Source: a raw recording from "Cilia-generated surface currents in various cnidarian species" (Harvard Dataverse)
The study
Live cnidarians of many groups (corals, anemones, corallimorpharians, zoanthids, octocorals, hydrozoans and jellyfish groups) were filmed after a concentrated suspension of fluorescent beads was applied, to trace any water movement along the body surface. There are usually three specimens or colonies per species, with no recorded treatments or controls.

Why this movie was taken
It is one recording of this survey, specimen #1 of three of the sea anemone Anemonia viridis, a solitary polyp with tentacles around an oral disc. Beads are 63-75 µm and appear as bright dots, clumps or clouds, or discs when out of focus; glow makes them look larger. Cilia are not labelled and no tissue stain is recorded; tints depend on the red fluorescence lighting. Magnified colour-camera view; the round black border is the edge of the optics. Orientation, µm/pixel and time of bead application are unknown. The excerpt, chosen for a steady view, has 300 frames 0.1668 s apart (one in 5 kept), from 15.0 to 64.9 s of a 267 s video. Beads can also move by sinking, leftover flow or the animal's own movements, and can stick in mucus; whole-view shifts, focus and brightness changes can come from the camera or operator.

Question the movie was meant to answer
Do beads move along the surface of this anemone, and if so where, in which direction and how steadily?

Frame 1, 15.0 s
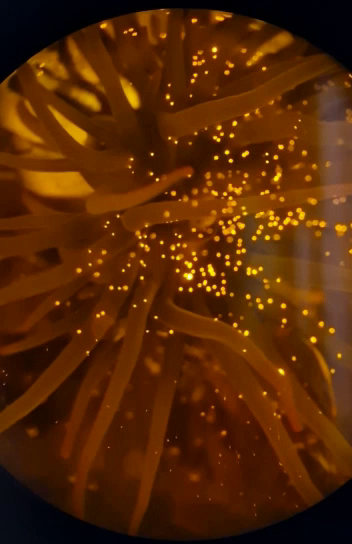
Anemonia viridis is a solitary polyp: a crown of long tentacles surrounds an oral disc with the mouth at its centre. Each tentacle is a hollow tube, an outer epidermis and inner gastrodermis separated by mesoglea, held out by fluid pressure and bent by its muscles. In this species the gastrodermis normally houses photosynthetic dinoflagellates, and the epidermis carries stinging cells, mucus glands and cilia. In other anemones, cilia and mucus carry particles across the disc and out along the tentacles, clearing sediment or moving food. The beads test whether such surface transport operates here, where it leads and how steady it is; the cilia themselves cannot be seen.

The polyp is expanded, with most tentacles extended and fanning outward from the crowded central region, so it is not in a contracted, defensive state. One tentacle curves with its tapered tip pointing inward over that region. Beads are unevenly distributed, dense over one side of the centre and the neighbouring tentacle bases and sparse along many outer tentacle shafts. Sharp and blurred beads lie side by side, so they occupy several depths, and some are probably suspended rather than touching epidermis. That patchiness may simply reflect where the suspension was delivered; one frame cannot show transport.

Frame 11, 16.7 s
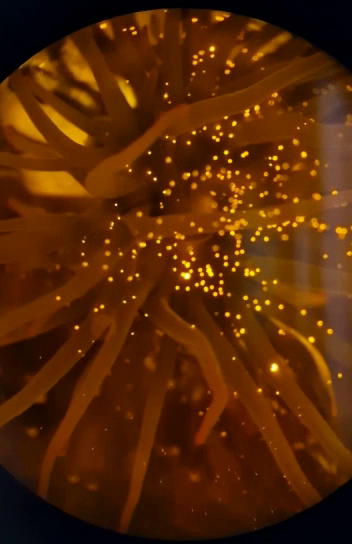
Two tentacles reposition within about 1.7 s while most of the polyp stays expanded. The inward-pointing tentacle swings its distal half off the central region until its tip reaches a neighbouring tentacle. On the opposite side, a long tentacle sweeps its outer half sideways and develops a sharp bend. Some adjacent tentacles shift more modestly. In sea anemones, such bending comes from uneven shortening of longitudinal muscle around a fluid-filled tube. Active bending is therefore likely here, although passive swaying in moving water could contribute.

The water over the crown is moving too. Beads over the tentacle bases, on the side away from the dense patch, travel together at roughly 1.5 bead-widths per second, approaching the centre on one side and leaving it on the other, toward the swinging tentacle. Finer specks between the outer tentacles stream outward at a similar or higher speed. The dense central patch only creeps sideways as a block, probably with the tissue beneath it. One large bright bead brightens where the bending tentacle had partly covered it, so this is uncovering rather than arrival. Leftover flow from bead application, tentacle stirring or cilia could drive the stream; this interval cannot separate them.

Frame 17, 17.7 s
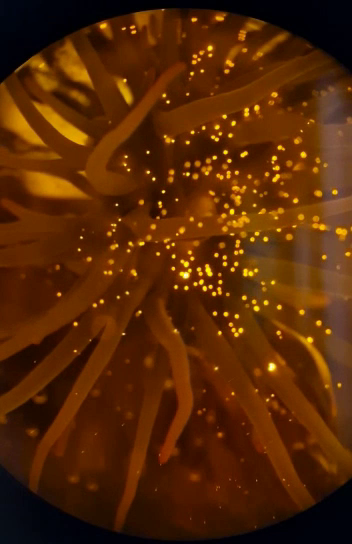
The two mobile tentacles keep repositioning over this second. The formerly inward-pointing one swings its outer part steadily farther from the disc, its tip clearing the neighbouring tentacle while the hooked bend nearer its base persists. The neighbour is not pulled along, so the earlier "reaching" may have been overlap at different depths rather than contact. The opposite tentacle sweeps sideways and partly straightens, as would happen if shortened longitudinal muscle relaxed while fluid pressure re-extended the tube. Several tentacles beside it shift the same way by less, so water motion may add to muscular bending.

One bead at the edge of the straightening tentacle keeps its place on the shaft as the shaft moves. It is probably stuck in mucus or held in the water layer next to the epidermis, so this displacement is carriage by the tentacle. Beads over the tentacle bases beside the dense patch behave differently: they keep streaming together across the centre toward the side of the formerly inward-pointing tentacle, at about 1.5 bead-widths per second and over several bases at once. The dense patch keeps its arrangement. The stream therefore belongs to water above the surface, and its driver is still unknown.

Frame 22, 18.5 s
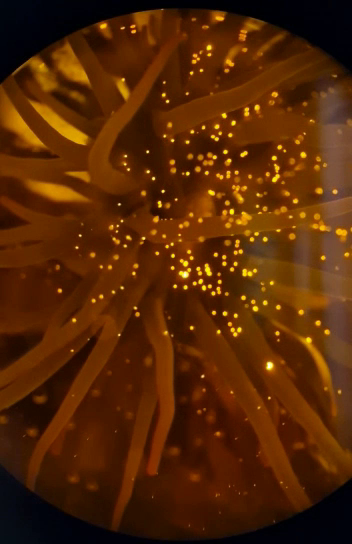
Both mobile tentacles are straightening and reaching outward, probably because longitudinal muscle on the inner side of each bend is relaxing while fluid pressure and mesoglea re-extend the tube. The formerly inward-curled tentacle opens its basal hook and its tip advances away from the disc. The opposite tentacle loses most of its kink, swings sideways over a neighbour and also extends its tip. Farther round the crown, another tentacle lowers gradually against the next one. Blurred beads lying deeper, beyond the tentacles, hold position throughout, so these are real tentacle movements rather than a whole-view shift.

The bead on the straightening shaft again travels sideways with it, strengthening the case for adhesion or capture in the near-surface layer. The dense central patch keeps its arrangement, but beads over the neighbouring bases still move as a group past the centre toward the side of the inward-curled tentacle, well over one bead-width each second. The same direction across several bases suggests a current above the crown rather than stirring by any one tentacle; sustained ciliary transport is still not shown.

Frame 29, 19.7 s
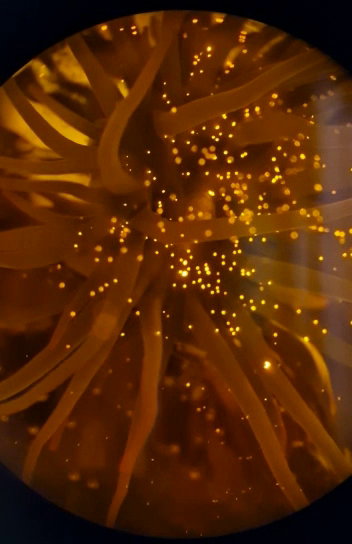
The tentacle crown keeps reshuffling while the polyp stays expanded. The tentacle that had kinked straightens further and swings its outer half across its neighbour until the two overlap. Farther round, one tentacle sweeps over another and a gap opens between them. Neither neighbour is dragged along, so they probably pass at different depths without sticking. The formerly inward-curled tentacle keeps reaching outward as its shaft shifts toward the bead-rich side. Neighbouring tentacles moving by different amounts fits separate muscular control better than one shared current, though passive sway may add to it.

The bead on the straightening shaft is again carried sideways with it. Beads over the bases near the formerly curled tentacle continue together past the centre at about 1.5 bead-widths per second, much farther than the slow shaft moves, while the dense patch barely shifts. Local stirring by that tentacle alone therefore explains too little; a current in the water above is likelier. Refocusing during this second sharpens the central beads, so their sharpness says nothing about a change of depth. No stream along the epidermis is evident.

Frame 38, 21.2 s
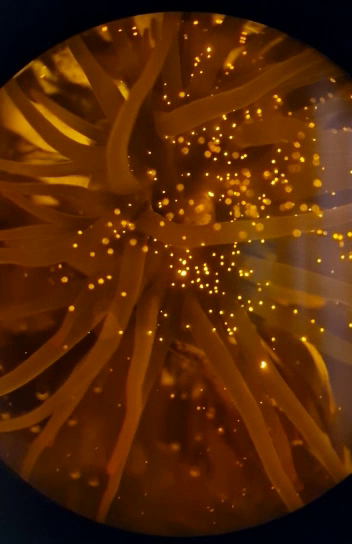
The polyp keeps repositioning tentacles independently, with no withdrawal of the crown. One tentacle separates from its neighbour and sweeps across the next, covering progressively more of it. Beside them, the formerly kinked tentacle moves the same way and its bend softens, faster at first and then slower. The formerly inward-curled tentacle opens its basal hook further. Its slow unbending fits relaxation of longitudinal muscle with fluid pressure restoring the tube, but water motion may help the neighbouring tentacles swing together. Blurred beads beyond them barely move, and one appears where the sweeping tentacle had covered it.

The bead on the formerly kinked shaft is still carried sideways with it, as expected for mucus capture. Beads above the tentacle bases on the side of that sweeping tentacle still move toward the curled tentacle, opposite to the sweep, but they have slowed to about one bead-width per second. The dense central patch changes little. Moving against the sweep argues that the tentacle is not dragging them, and slowing is what leftover circulation would do; slow ciliary flow is not excluded. No coherent stream runs along the disc surface.

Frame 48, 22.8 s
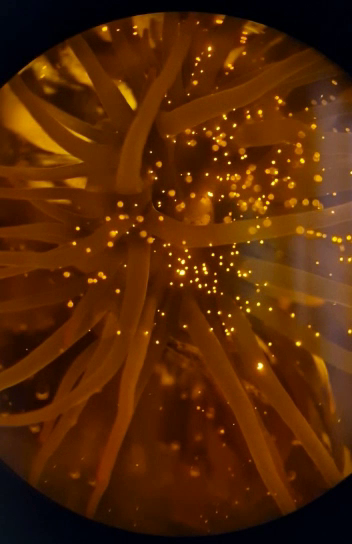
The polyp continues reshaping its open crown, and the formerly inward-curled tentacle loses still more of its bend. Its shaft and base both shift toward the bead-rich side, suggesting that muscle in the oral disc or tentacle base is acting as well as muscle along the shaft. On the far side of the disc, one tentacle slides further over its neighbour while a gap opens between two others beside it. Deep blurred features hold still, so these movements belong to the animal.

The bead drift noted earlier persists but keeps weakening: beads above the tentacle bases between these regions now move toward the formerly curled tentacle at roughly half their speed of 3 s before, as do several beside its base. Sharp and defocused beads move together and do not match the nearby shafts, so water flow is likelier than carriage in mucus. The fading favours a residual current over steady pumping, though a ciliary contribution cannot be excluded. The densest cluster barely moves, so transport is not disc-wide.

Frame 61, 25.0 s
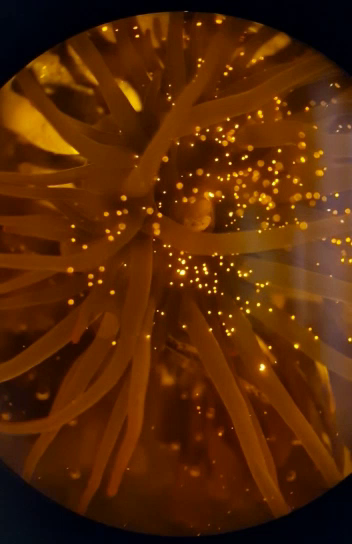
The polyp swings the formerly inward-curled tentacle steadily toward the bead-rich side until its shaft lies across the neighbouring tentacle. Its base moves less than its outer half, as expected if longitudinal muscle along one side is bending the fluid-filled tube, though flow may assist. Small beads appear behind the trailing edge as it passes, so at least some were hidden beneath it and uncovered rather than transported. Across the disc, the formerly kinked tentacle separates from the neighbour it overlapped and both tips become visible; neither was bound to the other.

Beads over the bases near the swinging tentacle continue drifting toward and past its base, roughly the way it sweeps, but more slowly again. Several beads on the bead-rich side creep in the same general direction, others farther out shift less, and the densest cluster stays almost fixed. The swing may stir the nearest beads, yet a drift that was present before it and is fading fits a weakening current in the water above; a weak ciliary contribution remains possible. A rounded pale body near the centre becomes more exposed as the adjacent tentacle bows away; it may be oral tissue or a tentacle seen end-on.

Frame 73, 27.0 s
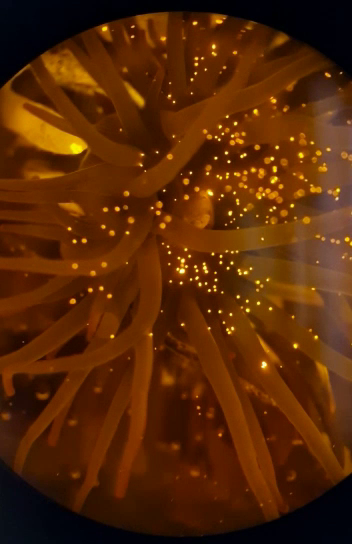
The polyp keeps swinging the formerly inward-curled tentacle across the bead-rich side, its outer half moving most. Nearby tentacles shift the same way and a gap opens behind it. Across the disc, a long tentacle lifts sideways and bends more sharply, bringing its downturned tip into view, while the pair that had separated briefly overlap and part again. Longitudinal muscle shortening on one side probably drives the sharpened bend; shared water motion may help the neighbours swing together.

A defocused bead beside the inward-curled tentacle barely moves as the shaft slides beneath it, so it floats above the epidermis and was not captured in mucus. Other defocused beads on both sides of the centre drift slowly in roughly the same direction, while the sharp beads of the dense central cluster shift less. This shared drift fits bulk water flow better than stirring by one tentacle. No stream converges on or radiates from the disc centre, so ciliary transport remains unproven.

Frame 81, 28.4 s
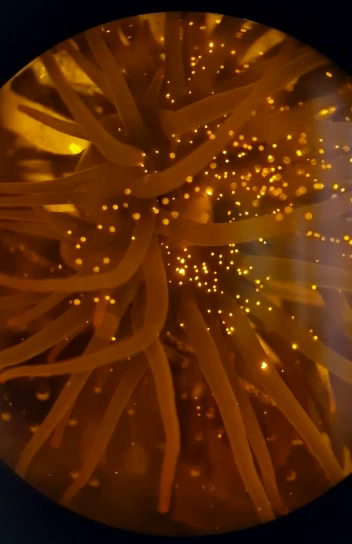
The polyp makes another round of independent tentacle swings. Beside the disc, one long tentacle sweeps steadily away from its neighbours, opening a gap, while the strongly bent tentacle crossing it tightens its bend and carries its downturned tip out of view. The formerly inward-curled tentacle pivots much farther over the bead-rich side and now crosses its neighbour. Its base barely moves, which fits one-sided longitudinal muscle shortening in the shaft, possibly aided by flow.

Beads near another laterally moving tentacle show how such movement stirs the water. As its shaft slides sideways, beads ahead of it are displaced the same way, whereas those behind edge the opposite way; both groups also creep toward the disc. The rear group loses its overlap with the shaft, so these beads are probably suspended rather than held in its mucus. Displaced water superimposed on a weak bulk drift best explains this pattern. The dense central cluster stays almost fixed, so no disc-wide ciliary stream is evident.

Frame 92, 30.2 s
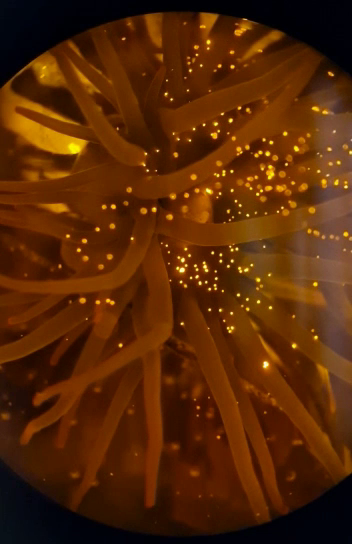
The polyp draws in the outer part of the strongly bent tentacle beside the disc while swinging it across its neighbour. Its tip comes back into view and moves inward quickly at first, then slows after about 29.4 s. Only then does the crossed neighbour sharply bend its outer end and pull its tip inward. Longitudinal muscle shortening probably drives both movements, although foreshortening could exaggerate the apparent shortening. Contact might have triggered the second response, but overlap alone does not prove touch. Other tentacles stay extended, so any response is local.

A bead behind the swinging shaft shifts slightly the same way without riding on it, consistent with water drawn into its wake. Over the disc, defocused beads on the bead-rich side still leave the centre. On the opposite side the drift has almost stalled and split: some beads still approach the centre while neighbours begin to creep outward. Fine specks between the outer tentacles, which streamed outward at first, have slowed to about a third of their early speed. This shared decline favours leftover circulation running down, though slower surface transport remains possible. The dense central cluster changes little.

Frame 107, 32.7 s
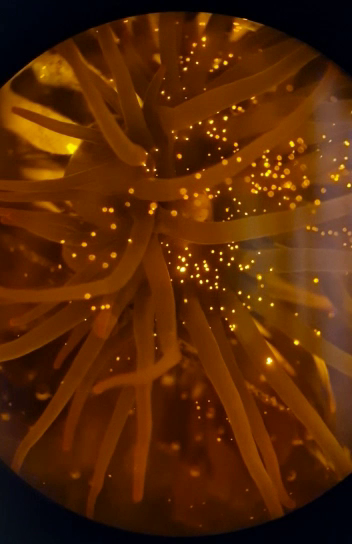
The polyp draws in the outer half of its strongly bent tentacle again. At first this half only swings outward, away from the disc, but after about 31.9 s its tip retreats quickly toward a sharpening elbow. One-sided longitudinal muscle shortening is probable, with tilting in depth exaggerating the shortening. The tentacle it crossed does the opposite: its hooked end opens early in the interval and its tip stretches outward, presumably as muscle relaxes and internal fluid pressure restores the tube. Its hook was therefore brief, and neither tentacle carries anything visible to the mouth, so separate spontaneous flexing now seems at least as likely as a contact response.

Beside the elbow, a small bead holds position as a slit opens between shafts, so exposure explains it better than transport. Defocused beads on this side of the disc now creep different ways, some toward the centre and others outward, while those over the centre keep their weak drift. Sheared or eddying water fits better than uniform bulk flow. The dense cluster barely moves.

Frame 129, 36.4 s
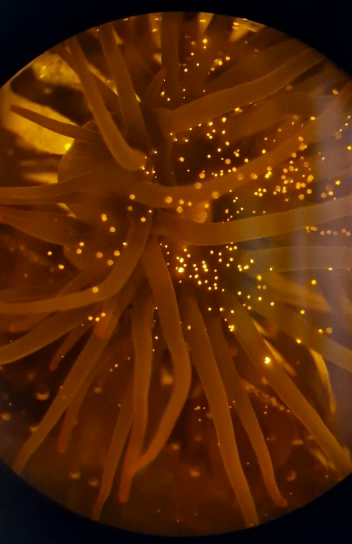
The polyp reverses the flexion of its sharply bent tentacle. The outer half draws closer to the disc until about 33.9 s, then the tight elbow opens into a broad arc, quickly until about 35.2 s and more slowly afterwards, leaving the tentacle nearly straight with its tip against or overlapping its neighbour's. Longitudinal muscle on the inside of the bend probably relaxed while internal fluid pressure re-extended the tube. With no visible particle delivered to the mouth and the neighbour never flexing strongly, this looks more like spontaneous searching than prey capture. A long tentacle on the other side also swings its tip toward it, opening a gap.

Defocused beads now creep mostly outward on two opposite sides of the disc, which weakens my earlier one-directional bulk-flow account. Diverging or eddying water fits; outward ciliary pumping is possible, but these beads appear to lie off the surface, some near the tentacles move differently, and the sharp central cluster barely shifts.

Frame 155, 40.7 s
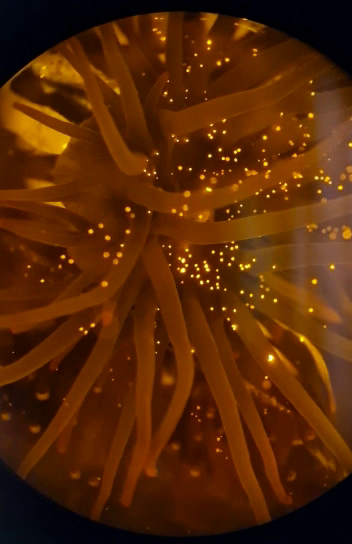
The polyp sends its recently straightened tentacle through one full swing. The outer part sweeps across its neighbour until about 38.5 s, holds briefly, then reverses, and by 40.7 s the tip is back at the neighbour's near side. The neighbour is not dragged along, so the overlap seen earlier left no lasting adhesion. The reversal probably reflects longitudinal muscle on opposite sides of the tube taking turns, as in spontaneous searching. Beyond the tentacle bases, a thin rounded sheet of tissue with fine radiating lines creeps outward into the dark gap beside it. It is probably part of the column or disc margin, with mesentery insertions showing through, filling slowly with fluid or tilting into view.

Defocused beads keep spreading outward on two opposite sides of the disc, and the loose group on the bead-rich side thins as it goes. This persistence strengthens the case for diverging flow, but one bead over a tentacle creeps toward the disc against its outward-moving neighbours. Between the outer tentacles, two small beads change alignment as they drift, as expected in sheared water. The sharp central cluster barely shifts. Layered flow above the surface therefore fits best; outward ciliary pumping could contribute but remains unproven.

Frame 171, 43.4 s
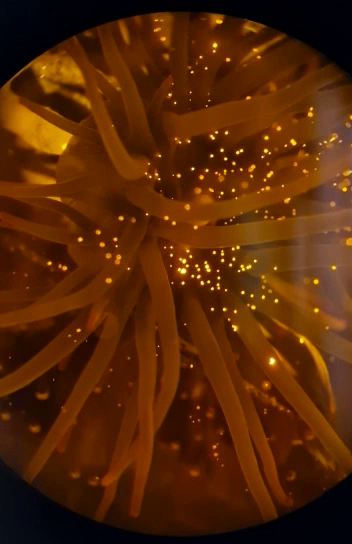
The polyp sends the same mobile tentacle into another swing across its neighbour, reversing the return seen before. The tip crosses most of the shaft within about half a second and then stays nearly aligned with it. After about 42.9 s the outer end swings free on the far side, projecting at an angle. The proximal shaft shifts more steadily, so longitudinal muscle is probably shortening at different places along the tube. The neighbour's tip edges the opposite way, so the tentacles neither stick nor move as a pair. This repeated sweeping fits searching, with no visible capture.

A bead that lay along the mobile shaft's edge is left behind, creeping only slightly outward, so it was suspended rather than held in mucus. Another long tentacle swings away from beads on the bead-rich side, exposing some. Defocused beads opposite keep drifting outward, and a close trio over a tentacle loosens, while the nearby exception still creeps toward the disc. The dense cluster barely shifts. Layered flow remains the best explanation, without evidence for a ciliary stream.

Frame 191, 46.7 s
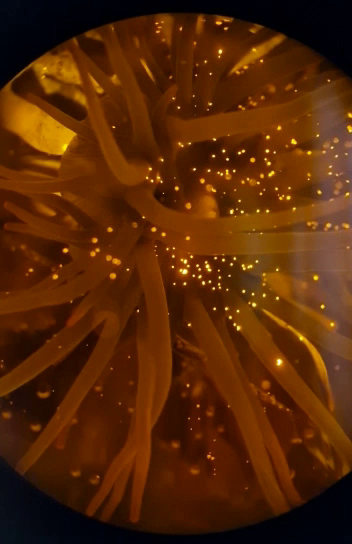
The polyp keeps its crown open while the formerly inward-curled tentacle swings back across the gap beside it, nearly closing that gap by 46.7 s. Beads that lay in the gap disappear under the shaft and small beads emerge along its trailing edge, so the tentacle passes over them without sweeping them along. The rounded pale body near the disc is progressively uncovered too. Another shaft on the bead-rich side shifts slightly, exposing blurred beads beneath it. Across the disc, the repeatedly sweeping tentacle straightens its angled end by about 44.5 s, then splays it outward again, probably through alternating longitudinal muscle shortening and relaxation.

Defocused beads floating over the tentacle bases drift slowly across the centre, and most beyond them continue outward the same way; outermost beads on the opposite side seem to spread outward instead. The dense cluster stays almost fixed. Flow above the surface that varies with place and depth still fits best; ciliary transport remains unproven.

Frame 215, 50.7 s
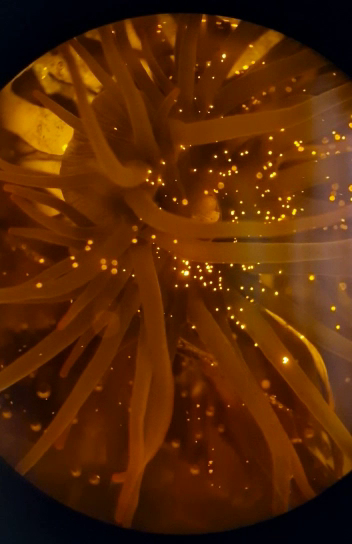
The polyp gathers several splayed tentacle tips on one side of the crown, then bends two tentacles there abruptly. Three overlapping outer ends converge until about 49.4 s. Between 50.0 and 50.7 s the shaft of one bows strongly and a short hooked tip projects from the overlapped ends, while a nearby tentacle, which had slid over its partner, angles its outer end and re-exposes that partner. One-sided longitudinal muscle shortening probably drives both bends. Their near-coincidence could reflect local nerve-net coordination, a shared water disturbance or chance; the rest of the crown stays extended and no capture is visible.

Small beads seen between these tentacles hold position through the bends, but they may rest on the substrate and so need not report flow at the tentacle surface; a tiny clump among them loosens outward. Defocused beads across the disc continue outward over the tentacles, now at about one bead-width per second. The dense cluster is not carried with them. Instead it turns by several degrees, its outer members most, while the substrate does not turn, so the tissue beneath the cluster is probably shifting. This supports layered flow without demonstrating ciliary transport.

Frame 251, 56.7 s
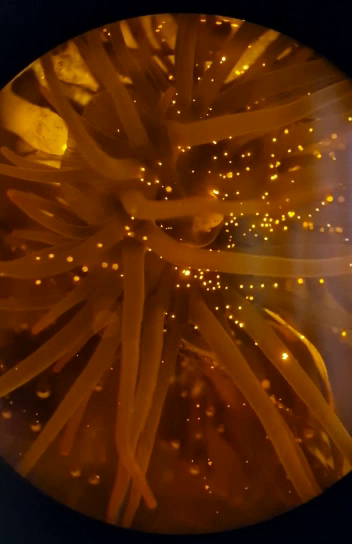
The polyp reverses the abrupt bends, pointing to a brief flexion, probably of longitudinal muscle, rather than a lasting withdrawal. The bowed tentacle pulls its hooked tip clear of its neighbour by 52.7 s, straightens by 53.7 s, then swings its shaft across the group, ending with its tip angled back over the others. The second bent tentacle straightens and covers its partner again. The formerly inward-curled tentacle loses its arc and sweeps across the rounded pale body, whose thin rounded lower margin emerges; oral tissue remains possible. On the far side of the bases the finely lined tissue sheet has spread farther and stands out as a rounded lobe, probably body wall or disc margin slowly inflating or tilting.

Beneath the crown, one bead of the tiny clump creeps steadily away while its partner and nearby small beads stay fixed, probably on the substrate. Above the tentacles, defocused beads keep moving outward on both sides regardless of these swings. On the side away from the dense cluster they now reach more than one bead-width per second, faster than earlier. A flow that strengthens is hard to explain as leftover circulation simply dying away; ciliary pumping, the polyp's own changing shape or a large slow eddy could drive it.

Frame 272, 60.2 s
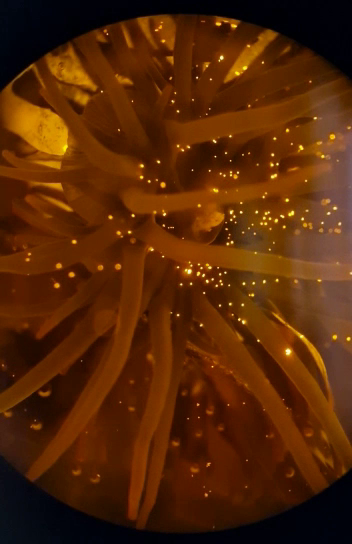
The polyp swings its previously bowed tentacle right across to the other side. Its tip uncrosses and straightens by 57.4 s, then the whole shaft arcs over the gap and covers the next tentacle by 59.7 s, before slowing. Longitudinal muscle along the leading side is probably shortening. The two shafts left behind overlap until the front one bows and their outer ends part at 60.2 s. The formerly inward-curled tentacle swings its outer half steadily off the rounded pale body, exposing more of it but not settling whether it is oral tissue.

A small bead beneath the crown disappears under the sweeping shaft and reappears in the same place, and another beside the shaft never moves. This strengthens the case that they rest on the substrate and do not report flow at the tentacle surface.

Over the tentacles, defocused beads still move outward on both sides, unevenly. Those on the side away from the dense cluster are fastest, about 1.5 bead-widths per second, whereas the cluster only shifts and turns slightly as a block. The diverging flow therefore persists well after the early currents faded, its driver still unresolved.

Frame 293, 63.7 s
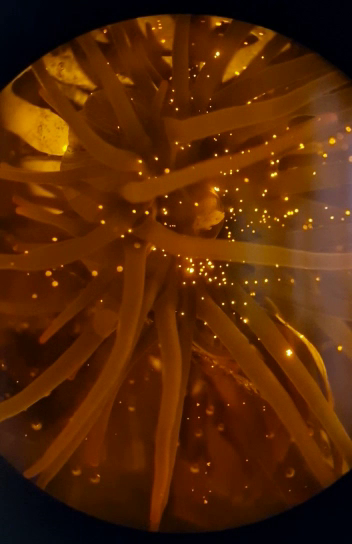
The polyp continues its independent tentacle swings. The two outer ends that had parted overlap again by 60.7 s, so that separation was brief, and the front shaft then swings slowly away from the neighbouring pair, where a hidden shaft emerges by 63.1–63.7 s. The formerly inward-curled tentacle pivots its outer half clear of the pale body, its base nearly still, probably by one-sided longitudinal muscle shortening. Beads on the body's edge are uncovered rather than delivered.

Near the tentacle bases, one bead steadily leaves a close trio while the other two stay put. The stationary pair is probably held in mucus or slow near-surface water, with the mobile bead in the layer above. Over the adjacent tentacles, defocused beads drift outward: the innermost scarcely moves, those midway out are fastest and the outermost is slower again. Height above the surface as well as distance from the centre probably sets their speed, which supports diverging flow over a nearly still surface layer. Ciliary pumping could help, but sinking water or circulation in the dish could do the same, and the dense cluster still shows no surface stream.

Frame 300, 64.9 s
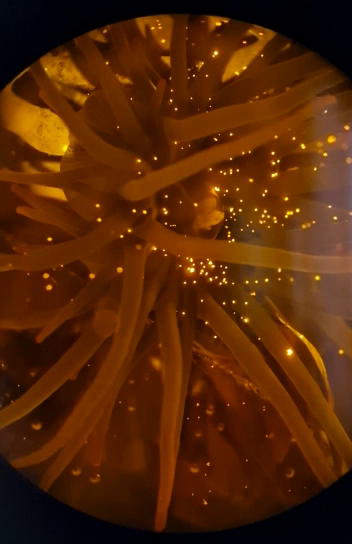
The polyp ends the excerpt expanded and still swinging its tentacles separately. In the overlapping pair at the edge of the crown, the front tentacle suddenly splays its outer end away from its partner around 64.1–64.4 s, probably by longitudinal muscle shortening on one side. The formerly inward-curled tentacle keeps pivoting away from the pale body about a nearly still base. Its shaft gradually hides one bead, while others appear behind its outer half, so these are covering and uncovering rather than transport.

Defocused beads above the opposite tentacles still drift outward while the innermost hardly moves, and the inner of two neighbouring outer beads moves about twice as fast as its partner. Such differences between neighbours fit layers at different heights above the surface. Over the excerpt, the overlying water first crossed the centre, slowed and reversed on one side, then moved outward there more strongly; no steady ciliary stream along the epidermis is demonstrated.

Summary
The polyp is a fluid-filled animal that probably moves each tentacle by shortening longitudinal muscle on one side, with internal pressure restoring the tube. It stayed expanded throughout while individual tentacles swung, bent and straightened. The inward-curled tentacle opened from 15.0 s and swept over the bead-rich side by 25–28 s, then made further swings. Another flexed sharply at 30–33 s, re-extended by 36.4 s and swept repeatedly across its neighbour until about 44 s. Two tentacles bent almost together at 50.0–50.7 s and straightened soon after. No visible capture or delivery to the mouth followed, so searching or spontaneous movement is likely. More slowly, a finely lined tissue sheet beyond the bases spread outward from about 33 s, and the dense bead cluster turned by roughly 13° from 32 to 65 s while the substrate did not turn, so the body itself was shifting.

Beads behaved in layers. The sharp central cluster stayed together as if resting on tissue. Beads above the tentacle bases first crossed the centre at about 1.5 bead-widths per second (15–20 s), slowed, and stalled or reversed on one side near 28–32 s. They then moved outward there with growing speed, again reaching about 1.5 bead-widths per second near 60 s. Passing tentacles stirred some beads and uncovered many others.

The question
The movie answers this partly. Beads do move, and not steadily: the current above the crown changed direction and speed within a minute. The early stream faded over 10–15 s, as did fine specks streaming outward between the outer tentacles, which fits leftover circulation. The later outward drift on opposite sides of the disc strengthened on one side, which simple decay does not explain; ciliary pumping, the polyp's own shape change or an eddy might. These beads appear suspended, so it is not clearly movement along the epidermis. The central cluster persists throughout, and one large bead stays on or near a tentacle shaft from 16.7 to 64.9 s. No steady surface stream is therefore demonstrated, and slow surface transport cannot be excluded.

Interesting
Tentacles repeatedly cross without visibly sticking or dragging one another (43.4, 57–60 s). This could mean that self-contact does not trigger adhesive stinging cells, or simply that they pass at different depths. Confidence is low. Side-view filming, then touching tentacles with self, non-self and prey tissue, would test it.

The outward drift grew after the early currents had died down. Cilia might be re-establishing a flow off the disc once the water settled, or the body's slow shape change might be displacing water. Confidence is moderate for the change and low for its cause. Filming for longer after bead application, with a dead or cilia-arrested polyp as control, would separate these.

The rounded pale body near the disc centre, most exposed at 64.9 s, has a thin margin around brighter irregular material. It could be protruding oral tissue, a mucus-bound food or waste mass, or a tentacle seen end-on. Confidence is low. Refocusing on it and watching for expulsion, ingestion or mouth movement would distinguish these.

